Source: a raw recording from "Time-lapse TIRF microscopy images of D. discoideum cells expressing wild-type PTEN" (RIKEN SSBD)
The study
PTEN, a PI(3,4,5)P3 phosphatase, shuttles between cytoplasm and plasma membrane. The set has one full field each of wild-type PTEN and seven mutants (PTEN1 to PTEN7) with progressively less positive charge in the C2 domain's c-alpha-2 helix, plus a short close-up.

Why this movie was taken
It is the PTEN3 field of that series. Living Dictyostelium, starved 4 h (cAMP pulses in the last 3 h) and under agarose, express HaloTag-fused PTEN3 labelled with TMR (grey). TIRF shows the glass-facing membrane; small spots within a cell are labelled molecules there, and can vanish by unbinding, blinking or bleaching. Spots outside cells are probably dye or debris. 234 frames at 30 per second, 2.20 to 9.97 s of the recording; the first 66 frames are omitted for a fading glow, of which a trace may remain. No stimulus, drug or gradient is recorded. Listed scale 0.033 µm per pixel, unverified, perhaps twofold too small. Smoothed, background-subtracted, not bleach-corrected; brightness is not comparable between movies. The bright top band and dark left margin are probably artefacts.

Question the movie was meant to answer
Where and for how long do PTEN3 molecules appear at the glass-facing membrane, and do they move? (Inferred from the record.)

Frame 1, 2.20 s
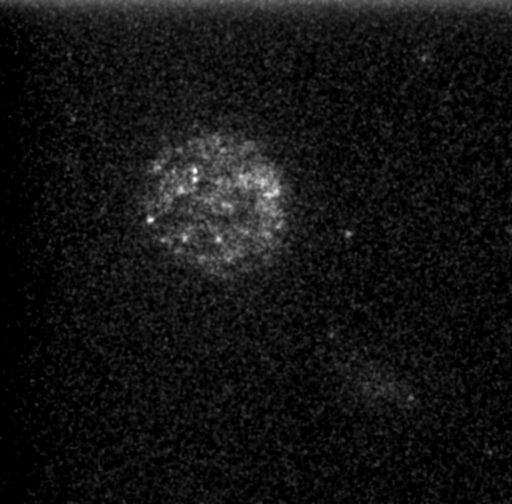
PTEN keeps a crawling *Dictyostelium* cell polarised by converting PI(3,4,5)P3 back to PI(4,5)P2. In other work, it leaves the PIP3-rich front and binds the rear and sides, shuttling between cytosol and membrane. Its N-terminal lipid-binding motif, phosphatase domain and C2 domain all help it dock on anionic lipids. The basic cα2 helix of C2 probably adds electrostatic grip, so PTEN3, with part of that charge removed, tests how much the helix contributes to binding, dwell time and lateral movement.

At this moment one cell has a broad, nearly round contact with the glass and no obvious pseudopod. PTEN3 reaches this basal region: about half a dozen sharp spots, including a close pair and one at the cell edge, are probably single molecules or small groups held long enough to register. The grainy haze between them probably combines cytosolic PTEN3 just above the membrane with molecules binding too briefly or diffusing too fast to form spots. The haze is stronger along one flank, which could mean more PTEN3 or simply closer apposition to the glass. A much fainter patch nearby is probably a second cell that expresses less or touches less closely. One frame cannot reveal dwell time or motion.

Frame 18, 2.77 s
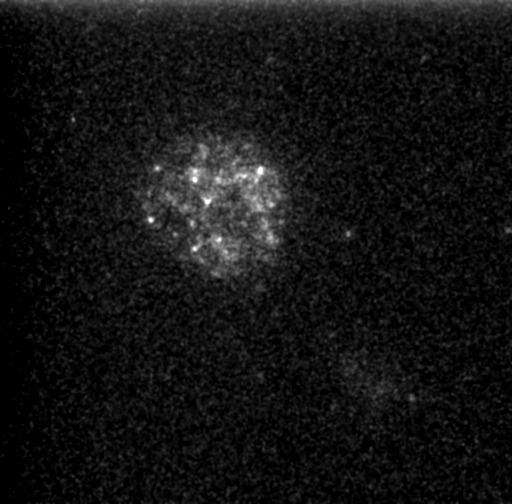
PTEN3 molecules keep landing on and leaving the basal membrane while the cell's outline stays essentially unchanged, so this is turnover rather than crawling. At the cell's flank where the haze was already stronger, a bright spot appears abruptly at 2.50 s and is still in the same place at 2.77 s, nearly 0.3 s later. Another near the cell centre holds its place from 2.63 to 2.77 s, whereas several others are far briefer. Such visits fit weak, reversible binding to anionic lipids, though blinking, bleaching or rapid diffusion could also end a spot. A low spot at 2.67 s and another at 2.77 s lie about 0.9 µm apart at the listed scale with nothing between them in time, so they are probably separate molecules.

The close pair, the spot at the cell edge and one lower spot stay put throughout, fluctuating in brightness. They could be firmly held PTEN3, but equally motionless spots persist outside the cell, so my earlier reading needs caution: some may be dye stuck to the glass.

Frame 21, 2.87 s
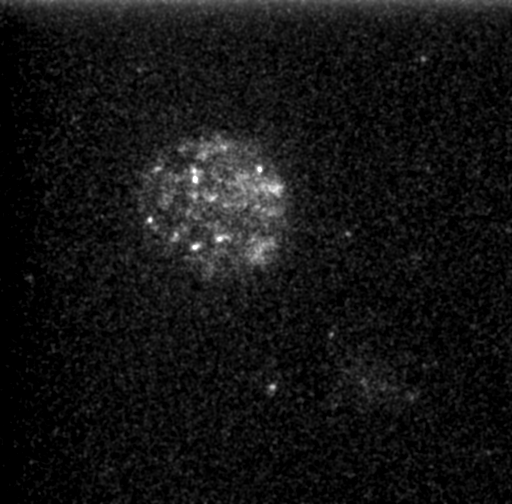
PTEN3 shows a short slide along the basal membrane here, alongside the usual exchange. The molecule near the cell centre that had kept its place since 2.63 s is still there at 2.80 s, then sits about 0.15 µm away at 2.83 s and 0.2 µm away at 2.87 s at the listed scale, slightly dimmer. Steps of that size suit a membrane-bound PTEN in one of its mobile states (about 0.05-0.15 µm²/s for wild-type or catalytically dead PTEN in other work, PMC6203803, PMC3542079), though a second molecule landing beside it cannot be excluded.

Other visits stay fixed. One spot just beside the cell centre is clear only at 2.80 s, so that molecule was probably visible for about one frame (33 ms) before unbinding, blinking or diffusing too fast to resolve. The bright flank spot has now held its place for almost 0.4 s. The two low spots can be followed from 2.80 s without travelling, so they are two separate sites.

The haze rearranges from frame to frame and gathers near the lower flank at 2.87 s, consistent with fast, unresolved molecules; the cell outline stays put. A bright spot also appears outside the cells at 2.83 s and dims in place, so abrupt appearance alone does not prove PTEN3 binding.

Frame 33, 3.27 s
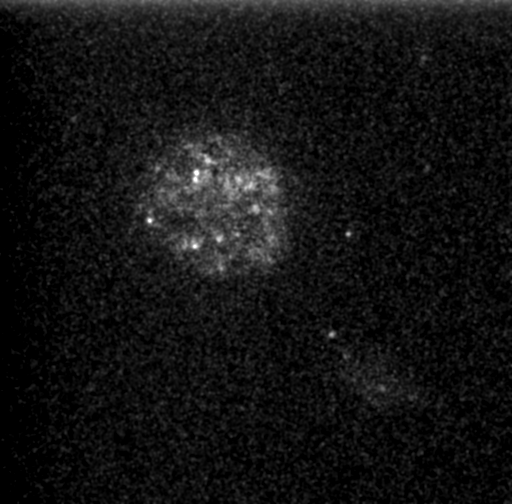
PTEN3 visits of three kinds run their course in this interval. The flank spot, present since 2.50 s, drops out between 2.87 and 2.90 s after about 0.4 s in one place. A new spot near the cell's margin is sharp by 2.90 s, stays fixed and is gone by 3.10 s, about 0.2 s. The central molecule that had begun to slide is followed to 2.93 s, about 0.2 µm from where it had rested, and is then lost. Fixed and sliding molecules therefore end alike, mostly within half a second. In other work immobilised TMR bleaches at only about 0.1 per second while most wild-type PTEN leaves within about 0.2 s (PMC6203803), so unbinding probably ends most of these visits.

The edge spot and two low sites remain in place. In the close pair, one member settles about 0.1 µm away by 3.27 s while its partner keeps its position, and other spots flash beside them around 3.07-3.10 s, so at least that member is not rigidly fixed to glass. Persisting for over 1 s does not by itself mark dye: in other work a minority of wild-type PTEN binds stably for several seconds (PMC6203803). Two spots outside the cells also brighten in place, so dye remains possible for motionless ones. The outline and flickering haze show no lasting change.

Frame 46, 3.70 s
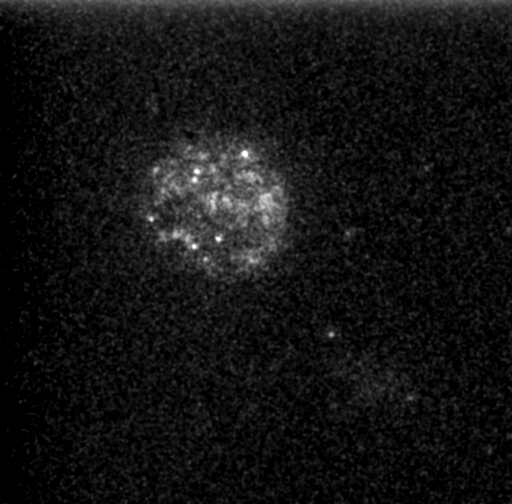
PTEN3 keeps sampling the basal membrane, and visits of different length now overlap. A spot near the lower flank, on the side of stronger haze, is present at 3.33 and 3.40 s in one place but absent at 3.27 and 3.47 s, so it lasted less than about 0.2 s. Another near the upper margin appears by 3.47 s and is still fixed and bright at 3.70 s, at least 0.23 s later. Others, including one between the two low sites at 3.57 s and one beside the close pair at 3.63 s, are each clear in only one sampled frame. One spot flashes just outside the cell at 3.40 s, so some brief events may be dye.

The close pair and edge spot have persisted for about 1.5 s. One member of the pair nearly vanishes at 3.57 s and returns in place at 3.63 s, which fits an immobilised dye blinking better than a fresh molecule binding the same site. The haze redistributes without a lasting trend, and the cell stays put.

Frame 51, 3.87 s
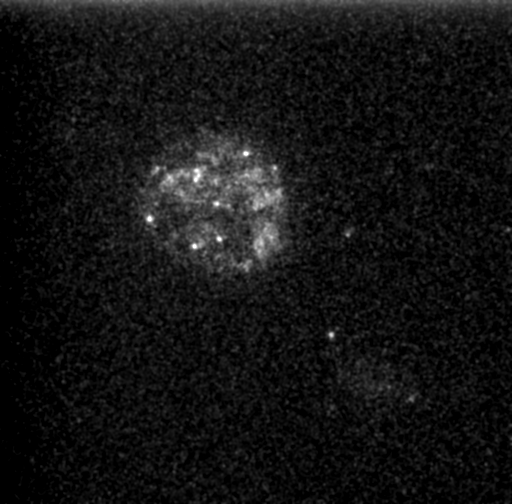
PTEN3 now lands near the cell centre, where two neighbouring spots appear together at 3.77 s, having been absent at 3.73 s. One stays in place through 3.87 s, dimming at 3.83 s before recovering, so it has been visible for about 0.1 s so far. Its partner is gone by 3.80 s. Another spot then appears about 0.75 µm away at the listed scale; covering that distance in 33 ms would need diffusion of about 4 µm²/s, several times faster than the most mobile membrane-bound PTEN in other work (about 0.4-0.9 µm²/s, PMC3542079, PMC6203803), so a separate binding event is likelier than one sliding molecule. A further spot beside the upper-margin one is clear only at 3.80 s.

The upper-margin molecule remains fixed after about 0.4 s. The close pair and edge spot have lasted nearly 1.7 s, which fits either stably bound PTEN3 or dye. Haze keeps returning along the lower flank but changes shape every frame, consistent with fast exchange or diffusion there, or with closer membrane contact. The outline shows no protrusion.

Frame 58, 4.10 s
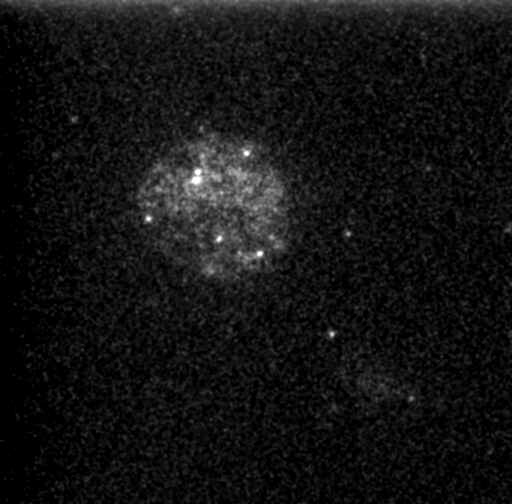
PTEN3 turns over at two sites here. The molecule near the cell centre is lost by 3.90 s, having been visible for only about 0.1 s. One of the two long-lived low sites also disappears between 3.87 and 3.90 s and has not returned by 4.10 s. Its brightness stayed level for about 1.1 s after a one-frame arrival and then fell in one frame, as a single molecule would. In other work an intermediate class of wild-type PTEN leaves at about 1 per second, some ten times faster than TMR bleaches (PMC6203803), so unbinding suits this stay at least as well as bleaching; a long blink is also possible.

A new spot near the lower flank is present from 3.97 s and still fixed at 4.10 s, while another below the upper-margin molecule is clear only at 4.00 s. The upper-margin molecule has now held still for over 0.6 s. One member of the close pair brightens sharply at 4.10 s, perhaps because a second molecule bound beside it.

Outside the cell, a spot stays put from 3.90 to 4.03 s and then vanishes, so dye on glass can mimic these short PTEN3 visits. The haze looks more even at 4.10 s, but this is within its usual flicker.

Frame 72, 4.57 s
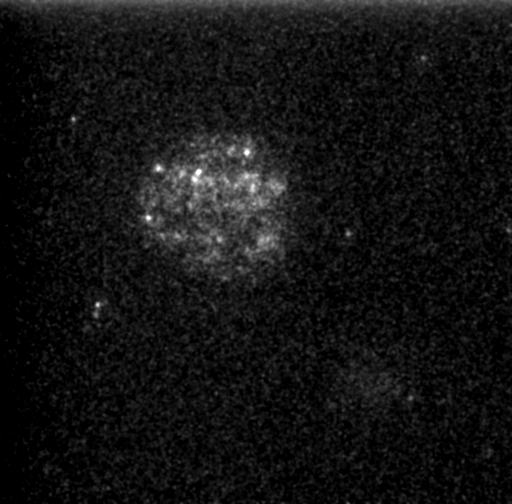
PTEN3 keeps exchanging at the basal membrane, again with little sign of sliding. The lower-flank molecule is gone by 4.13 s, so it was visible for about 0.15 s. A molecule beside the fixed upper-margin spot appears by 4.20 s, holds its place and is gone at 4.53 s, a stay of about 0.3 s. Another, just inside the edge spot, is clear only at 4.27 s, while one on the opposite part of the upper margin appears at 4.40 s and is still there at 4.57 s.

The original upper-margin spot has now lasted about 1.1 s with almost no movement. It was seen to arrive inside the cell, so it may be PTEN3 in a stable binding state rather than old dye. In the close pair, one member is lost from 4.43 to 4.50 s and returns in place by 4.53 s, which fits a blinking dye on a molecule that stayed bound; its surge at 4.10 s was already over by 4.17 s. The remaining low site is only faint at 4.57 s, so its loss is unproven. The cell's outline is unchanged, and the haze shows only its usual flicker.

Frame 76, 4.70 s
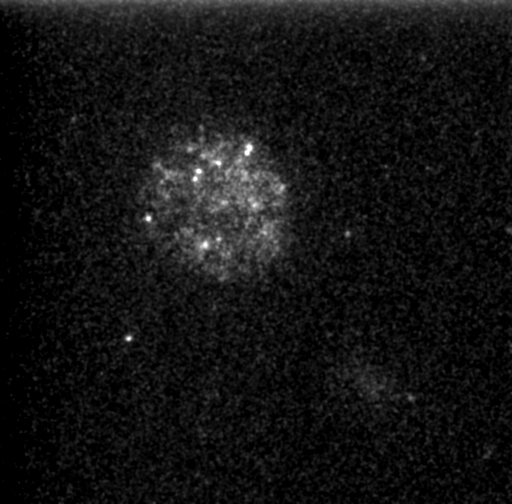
PTEN3 shows several short, stationary visits in this interval. One molecule next to the close pair holds its place at 4.60 and 4.63 s and is gone by 4.67 s, about two frames. Another, below the fixed upper-margin spot, is weak at 4.60 s, sharp at 4.67 s and lost by 4.70 s. The molecule on the opposite part of the upper margin fades from 4.60 s and is no longer distinct at 4.70 s, ending a stay of at least 0.2 s.

At 4.70 s new molecules seem to land. One appears immediately beside the fixed upper-margin spot, which remains, so it is probably a second molecule rather than a jump. Another brightens near the remaining low site, where there was only weak signal at 4.67 s. That low site is still there, so its faintness at 4.57 s was not loss.

A bright spot on bare glass also appears by 4.67 s, so dye could mimic such arrivals. The basal contact shows no lasting change.

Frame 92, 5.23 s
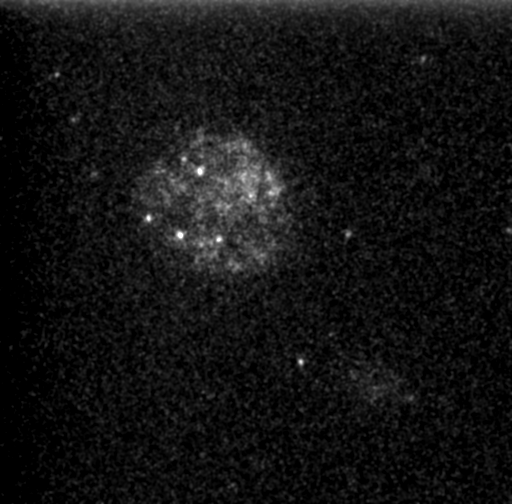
PTEN3 keeps exchanging at the basal membrane, but here two of the longest-lived spots also end. One member of the close pair is last seen at 4.80 s, after about 2.6 s in place, and is still missing at 5.23 s. It had blinked off before, so a long dark state is possible; bleaching and release from a stable binding state are about equally slow in other work (both near 0.1 per second for wild-type PTEN, PMC6203803), so this loss alone does not separate them. At the upper margin, the newcomer that made a doublet at 4.70 s goes first; a single fixed spot remains to about 5.0 s and is lost by 5.07 s, giving that site about 1.6 s.

Shorter visits continue. A molecule between the edge spot and the low site is present by 5.07 s and holds its place, brighter, through 5.23 s. Another inside the cell is seen at 5.03 and 5.07 s and one at the upper margin at 5.07 and 5.10 s, two frames each, while one beside the low site is clear only at 5.13 s. Spots also flash on bare glass, so some may be dye. The contact shows no lasting change.

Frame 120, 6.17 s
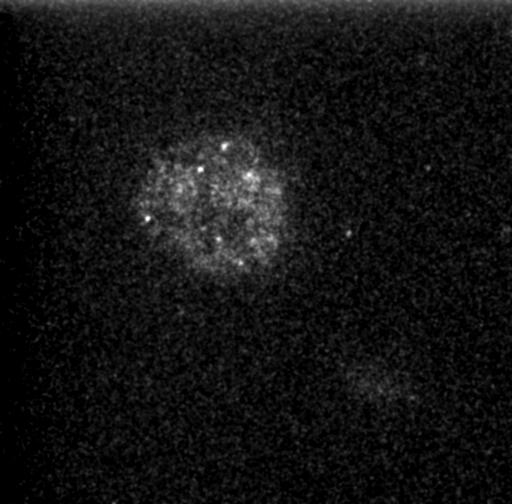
PTEN3 shows two overlapping visits near the cell edge here, not one molecule sliding. The molecule between the edge spot and the low site, seen since 5.07 s, keeps its place until 5.37 s, a stay of about 0.3 s, and is gone at 5.40 s. A second molecule lands about 0.5 µm from it at the listed scale, nearer the edge, at 5.33 s. Both are present at 5.33 and 5.37 s, so the newcomer is a separate landing. It stays to 5.50 s, dimming with little movement, and is gone by 5.53 s.

Other visits remain brief. A molecule beside the edge spot is sharp at 5.40 s and lost at 5.43 s. Upper-margin spots at 6.00 and 6.17 s lie about 1.1 µm apart and are both visible at 6.07 s, so they too are separate molecules.

The edge spot, low site and surviving close-pair member have now lasted almost 4 s, but not all are rigid. Compared with the start, the survivor has crept nearly 0.2 µm and the edge spot about 0.1 µm, while the low site and the spots on bare glass have not moved measurably. The low site therefore still fits dye on glass, whereas the other two probably belong to the cell. The pair's lost member has not clearly returned. The basal contact keeps its outline.

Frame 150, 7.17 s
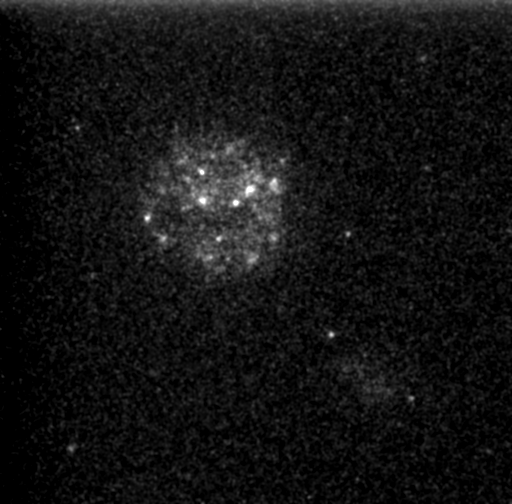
PTEN3 arrivals look denser here: at 6.67 s four spots cluster around the surviving close-pair site, and at 7.17 s three bright ones lie across the upper-central membrane, none of which was there at 7.00 s. The first cluster is partly gone by 6.70 s and only one of its newcomers outlasts 6.80 s. Spot numbers at 6.67 and 7.17 s stay within the ordinary frame-to-frame scatter, so chance overlap explains them without a local increase in binding.

Some visits are longer. The upper-margin spot holds from 6.07 to 6.47 s and is gone by 6.50 s. A lower-margin molecule stays fixed from 6.17 to 6.67 s, then is lost. A spot below the close-pair site is seen intermittently from 6.37 s and steadily from 6.47 to 6.94 s, creeping about 0.15 µm at the listed scale, possibly slow diffusion.

The close-pair survivor also settles about 0.1 µm away while the low site stays put. It is visible in essentially every frame, so this is the same spot creeping rather than a neighbour replacing it, which argues against dye fixed to glass. A bare-glass spot fixed from 6.74 s shows dye can mimic long stays. The contact outline is unchanged.

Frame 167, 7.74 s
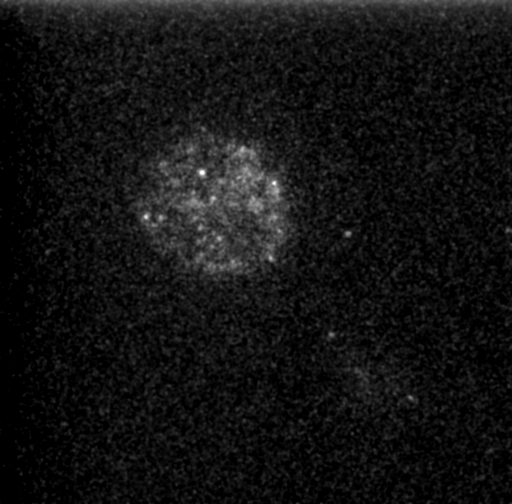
PTEN3's three upper-central visits end unevenly, and one seems to include a short slide. All three sites are dark at 7.27 s. One of them had shifted about 0.25 µm at the listed scale between 7.20 and 7.24 s, and a spot is bright again beside its new position at 7.34 s. A spot also returns about 0.2 µm from another of them, faintly at 7.30 s and sharply at 7.34 and 7.37 s, below the close-pair survivor. Blinking molecules that drifted a little while dark would explain both returns; fresh landings nearby would look the same. Both are gone by 7.40 s, so the crowding leaves no lasting binding domain.

At 7.47 s a broad, smeared signal sits beside the second position, and this is gone by 7.54 s. It could be a molecule diffusing during the exposure, or several PTEN3 molecules unresolved together.

The survivor and low site remain in place, the low site only faint at 7.74 s, as it has been before. The edge spot is still there but has been dimmer on average since 7.60 s. On bare glass, the spot fixed since 6.74 s falls to about half its brightness after 7.34 s, so immobile dye can also change in steps. The contact outline is unchanged.

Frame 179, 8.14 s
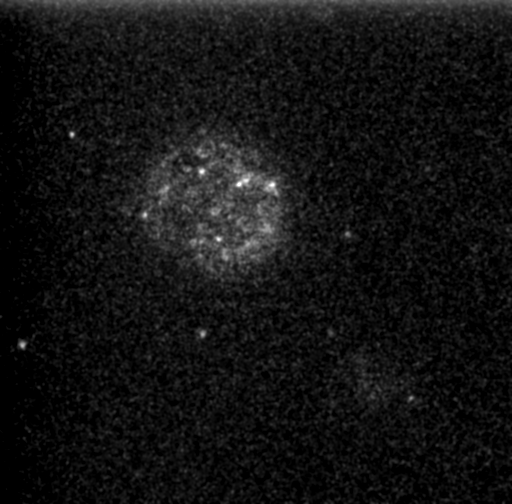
PTEN3 here forms its brightest cluster so far, inside the upper flank. Only weak haze marked the place at 7.90 s, yet by 7.97-8.00 s an intense, elongated signal has appeared. It then resolves into two main spots about 0.3 µm apart at the listed scale; total signal falls while the lower spot sharpens and keeps its place. Several molecules landing together, with some soon lost or spreading away, would fit; so would an aggregate or a labelled vesicle touching the membrane. It has lasted nearly 0.2 s, too briefly to call a binding domain.

Shorter visits continue. A molecule near the centre is seen at 7.84-7.87 and 7.94-7.97 s, shifting about 0.2 µm before being lost, which could be slow diffusion. A broad spot at the lower flank is gone by 8.07 s.

The close-pair survivor persists and the low site brightens again, confirming flicker rather than loss. The edge spot remains but has weakened, falling to about half its former brightness around 8.04-8.10 s before partly recovering. Three spots appear on bare glass at 8.14 s, so dye is still arriving. The contact outline is unchanged.

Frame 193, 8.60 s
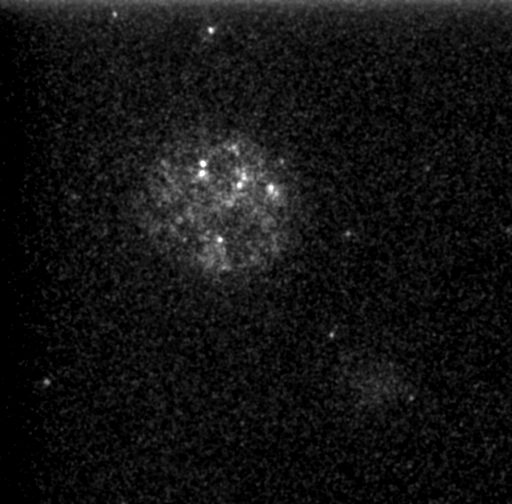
PTEN3's cluster inside the upper flank persists, so the fall in signal soon after it formed was not the start of its loss. It dims at 8.20 s, brightens at 8.30 s, gains a third spot by 8.44 s, and at 8.60 s still has two. Its lower spot has held still for about 0.6 s. Repeated binding at a favourable patch is possible, but a blinking aggregate would look the same.

The edge spot, present for about 6 s and already weaker in recent frames, drops at 8.37 s and is gone from 8.40 to 8.60 s. It had crept about 0.25 µm from its starting position at the listed scale, along with the margin. A partial dimming followed by full loss could mean more than one labelled molecule, or membrane lifting slightly from the glass before the last dye bleached or detached. A brief spot about 0.5 µm inward at 8.37 s overlaps its fading, so it is probably a separate molecule.

At 8.50 s a bright spot appears about 0.3 µm from the close-pair survivor, on the side opposite its lost partner, so it is a new landing rather than the partner recovering. Several central spots, clear only at 8.20 s, fit brief visits. The contact outline is unchanged.

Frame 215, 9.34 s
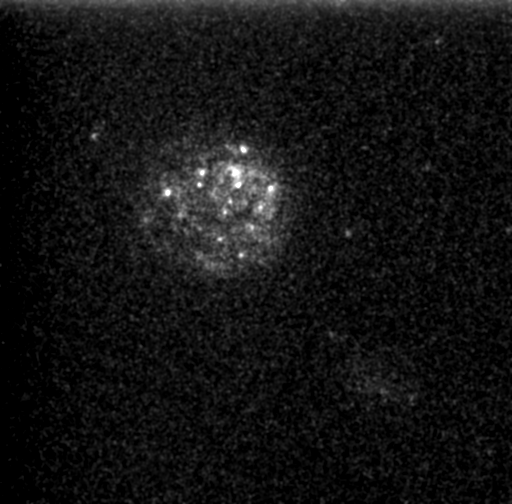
PTEN3 again combines brief landings with stays long enough to follow, and the longer stays show almost no sliding. One molecule near the cell's margin, absent at 8.84 s, is bright by 8.94 s and keeps its place through 9.34 s, about 0.4 s. It lies roughly 1 µm inside the lost edge spot at the listed scale, so it is a new landing rather than that spot emerging from a dark state. Another at the upper margin appears by 9.00 s and is still fixed over 0.3 s later, and a weaker one near the centre has been visible since 9.14 s. In contrast, the close-pair survivor's new neighbour is gone by 8.64 s, a stay of about 0.1 s.

The cluster inside the upper flank keeps changing shape, but its lower spot stays fixed, now for about 1.3 s, favouring stably bound, immobilised or aggregated protein over rapid exchange.

At 9.34 s about a dozen spots are visible together, near the top of the usual range. The earlier bursts were transient, so one frame does not show that recruitment has increased. The contact outline is unchanged.

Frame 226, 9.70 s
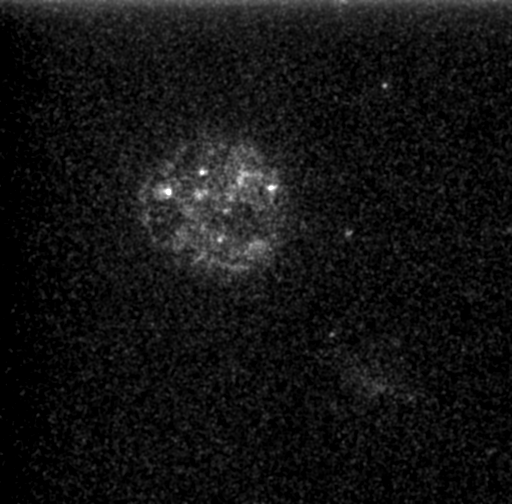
PTEN3's crowded moment at 9.34 s passes quickly: of about a dozen spots, roughly five are distinct at 9.70 s, which fits chance overlap of short visits rather than rising recruitment. The cluster inside the upper flank also ends. Its lower spot is bright until 9.47 s and lost by 9.54 s, after about 1.5 s in place, leaving only haze. That abrupt end fits bleaching or release of a small group, and argues against a permanently attached aggregate.

The upper-margin molecule holds still to 9.64 s and drops out in one frame, a stay of nearly 0.7 s. A brief neighbour beside the bright flank spot at 9.40 s is replaced at 9.47 s by one closer to the cluster, which could be a short slide or a separate landing.

The bright spots on opposite flanks, the close-pair survivor and the low site persist, and the weak central molecule has lasted over 0.5 s. A bare-glass spot flashes at 9.64 s, so dye can still mimic short visits. The contact shows no lasting change.

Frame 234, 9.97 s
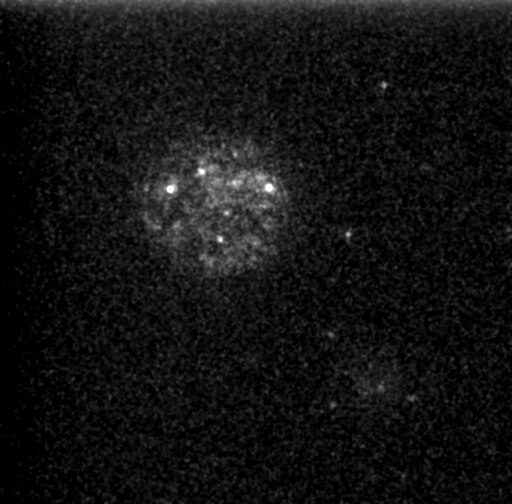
PTEN3 mixes another close landing with small local movement as the recording ends. At one flank, a second spot is resolved about 0.3 µm from the existing one at 9.74 s at the listed scale. By 9.80-9.84 s the signal is elongated, and from 9.90 s a single round spot sits where the original one was. A second molecule probably bound nearby for about 0.1 s while the first stayed.

On the opposite flank, the bright spot creeps inward by roughly 0.1 µm over 0.3 s while the low site stays put, so the shift is not stage drift. Slow diffusion or an overlapping neighbour could explain it. A weak central spot also holds its place throughout, whereas others last one or two frames.

Across the movie, PTEN3 appears over most of the contact, with denser haze and more landings toward one side but no sharply bounded domain. Most resolved visits last under 0.2 s and show little sliding. Among the longest stays, the low site is as motionless as dye on glass, while the close-pair survivor crept and probably belongs to the cell.

